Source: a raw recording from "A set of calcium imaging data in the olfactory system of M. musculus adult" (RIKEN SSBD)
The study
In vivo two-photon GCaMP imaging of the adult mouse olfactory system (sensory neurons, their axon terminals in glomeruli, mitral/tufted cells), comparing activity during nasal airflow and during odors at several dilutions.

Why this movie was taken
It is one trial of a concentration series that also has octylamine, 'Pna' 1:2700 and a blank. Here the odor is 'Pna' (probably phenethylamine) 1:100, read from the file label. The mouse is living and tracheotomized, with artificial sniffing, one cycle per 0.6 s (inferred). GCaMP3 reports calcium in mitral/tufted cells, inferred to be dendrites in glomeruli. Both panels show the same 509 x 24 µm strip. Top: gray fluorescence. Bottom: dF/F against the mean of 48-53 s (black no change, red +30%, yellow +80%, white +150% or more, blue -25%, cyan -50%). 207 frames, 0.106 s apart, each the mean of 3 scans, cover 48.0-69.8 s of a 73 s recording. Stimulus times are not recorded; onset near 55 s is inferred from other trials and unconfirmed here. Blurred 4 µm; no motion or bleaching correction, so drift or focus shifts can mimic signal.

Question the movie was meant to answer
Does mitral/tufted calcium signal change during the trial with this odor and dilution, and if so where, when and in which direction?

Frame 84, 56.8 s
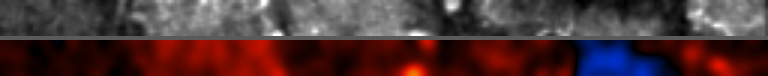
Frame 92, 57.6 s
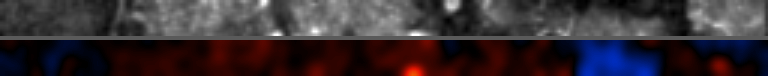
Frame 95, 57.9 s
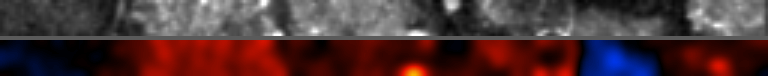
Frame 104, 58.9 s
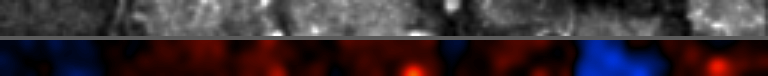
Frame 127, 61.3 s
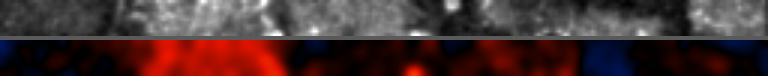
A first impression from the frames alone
Drive not caused by odor seems to be held down during Pna and breaks through as one burst near its presumed end. Frames show small sniff-paced pulses from 56.8 s that shrink toward 61.0 s. A surge then spans the whole glomerulus at 61.3-61.7 s and drains by 62.4 s, just as the edge dendrite, hotspot and suppression subside. The notes say the blank trial drives this glomerulus earlier and harder during the same window. Inference: Pna restrains an airflow- or delivery-linked input, through lateral inhibition or receptor antagonism, and the burst is release from that restraint. A true offset response or a valve artifact remains possible. It matters because an offset peak would usually be scored as an odor response.

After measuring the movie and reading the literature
Large burst as odor ends in blank-driven glomerulus
In one relay station of one mouse's smell system that also responded in the no-odor trial, one large burst came near the presumed end of the odor in three of four odor trials; this may be a concealed input breaking through, but the cause was not tested.

First, what is missing. There is one blank, one trial per condition, one mouse, no valve log and no sensory-terminal imaging, so cause and site are untested.

What is seen is clear. Under Pna 1:100 the second glomerulus pulses with each sniff, the pulses fall from 0.36 to 0.18 dF/F, and a whole-width surge reaches 0.98 at 61.54 s and is gone by 62.5 s. Three of four odor trials end this way: both Pna dilutions (0.98, 1.03) and octylamine 1:2700 (0.55). Octylamine 1:100 does not, and the blank does not. In the blank the first sniff is largest, 0.75, and the train fades to 0.28. Between 57 and 61 s four of four odor trials lie below that blank, by about 40% under Pna.

The display's 4 um blur, three-scan means and omitted motion correction are unlikely to produce a burst: I measured the gray panel, local shifts were at most 0.3 displayed pixels, the neighbor was flat, and the event spans many frames. The excerpt contains both onset and end of the response. Averaging does blur the burst's timing within a sniff.

The reading that odor holds down a blank-type drive, then releases it, is my leading account at about 40%. The burst exceeds the concurrent blank pulse 2.7 times, so release alone falls short; part of the input must have escaped adaptation, or rebound was added. The dim first glomerulus peaks at onset in the blank and at the end in two of two Pna trials.

Several measurements oppose it. The second sniff of the Pna 1:100 burst is 0.30 against 0.68 in the blank's second sniff. Octylamine 1:2700 ends 0.7 s before the blank drive. Octylamine 1:100 holds down hardest and gives no burst. Pna's effect hardly changes with a 27-fold dilution. The pattern inside the glomerulus resembles nearly all blank sniffs and Pna pulses, so it cannot mark the drive as unadapted.

Rebound (25%), a trace-amine preference with line residue (22%) and a pressure transient (10%) remain. The fifth glomerulus does rebound in this strip.

The nearest paper opened, PMC6768483, reports post-odor responses at low but not high concentration and pressure-sensitive glomeruli. What may be new is narrower: in one glomerulus, odor lowers a blank-driven signal and its end brings a burst larger than that signal. Ten searches and an unread source paper limit even that.

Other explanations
1. OFF response or post-inhibitory rebound of G2, independent of the blank drive: about 25%. For: G5 in this strip rebounds to 0.40 (Pna100), 0.39 (Pna2700) and 0.58 (Oca100) after suppression; the short, steep burst is unlike the blank's fading train. Against: G2 was above baseline under Pna, and the most suppressed trial has no burst.
2. Inverted-U dose response: G2 prefers trace amine, the blank carries residue, and the burst marks falling vapor. About 22%. For: blank > Oca2700 > Oca100; a single short burst fits a concentration sweeping through a preferred range. Against: the two Pna dilutions give nearly the same hold-down and burst.
3. Valve or pressure transient at odor end: about 10%. For: pressure-sensitive glomeruli are published. Against: 0 of 1 blanks and 0 of 1 Oca100 trials show it, though adaptation or suppression could hide it.
4. Motion, focus, bleaching, display, averaging or excerpting: under 2%. Against: local registration, flat neighbor and 2 other movies with it.
Remaining probability is for mixtures or causes not listed.

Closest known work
Nearest: PMC6768483 (opened). Lateral-bulb sensory glomeruli that respond after odor removal at 0.1% but not 1%; clean-air trials show ventral glomeruli responding to vacuum onset and pressure change. Same: post-odor response, weaker or absent at the higher concentration (here in octylamine only, 1 trial each). Different: no odor hold-down of a blank-driven signal is described in the passages read, and it is not mitral/tufted imaging. Left as new: the pairing, in one glomerulus, of a blank drive lowered by odor and an end burst larger than that drive.
PMC13066794 (opened): OFF responses in mouse bulb, suggested to come from release of inhibition. Different: persistent, population-level.
PMC3578271 (opened): offset responses in juxtaglomerular neurons (3%) and glomerular regions (2%).
PMC7335155 (opened): antagonism in sensory neurons; passages read describe no burst on removal.
PMC6397952 (opened): mitral/tufted cells tuned to a drop in concentration.
PMC11908152 (opened, a check, only the heading came back; abstract opening): nonmonotonic mitral/tufted dose responses, relevant to rival 2.
PMC9352350 (opened): high odor sensitivity of glomeruli and control of inter-trial contamination, relevant to rival 2.

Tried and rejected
Motion or focus: global and local registration plus a flat neighbor reject it.
Simple bleed from G2 into G1: ratios inconsistent.
Release of the concurrent drive alone: too small by 2.7 times.
Withdrawn from my first draft: that the burst's pattern inside G2 matches the blank's onset and not its late pulse. Over all 10 blank sniffs it correlates 0.64, 0.54, 0.65, 0.28, 0.52, 0.39, 0.66, 0.59, 0.36, 0.11, and 0.50-0.75 with the trial's own 8 pulses; quiet blank frames reach at most 0.24. It says the same dendrites respond, no more.
Also withdrawn: that the blank-type drive ends together in every trial (Oca2700 does not).
Hotspot half-decay and a fixed G5 threshold trip at the window start in some trials, so they were not used to date odor end.
Cannot be run: repeated blanks, logged valves, varied odor duration, sensory-terminal imaging. A check failed on syntax and was rerun as a check.

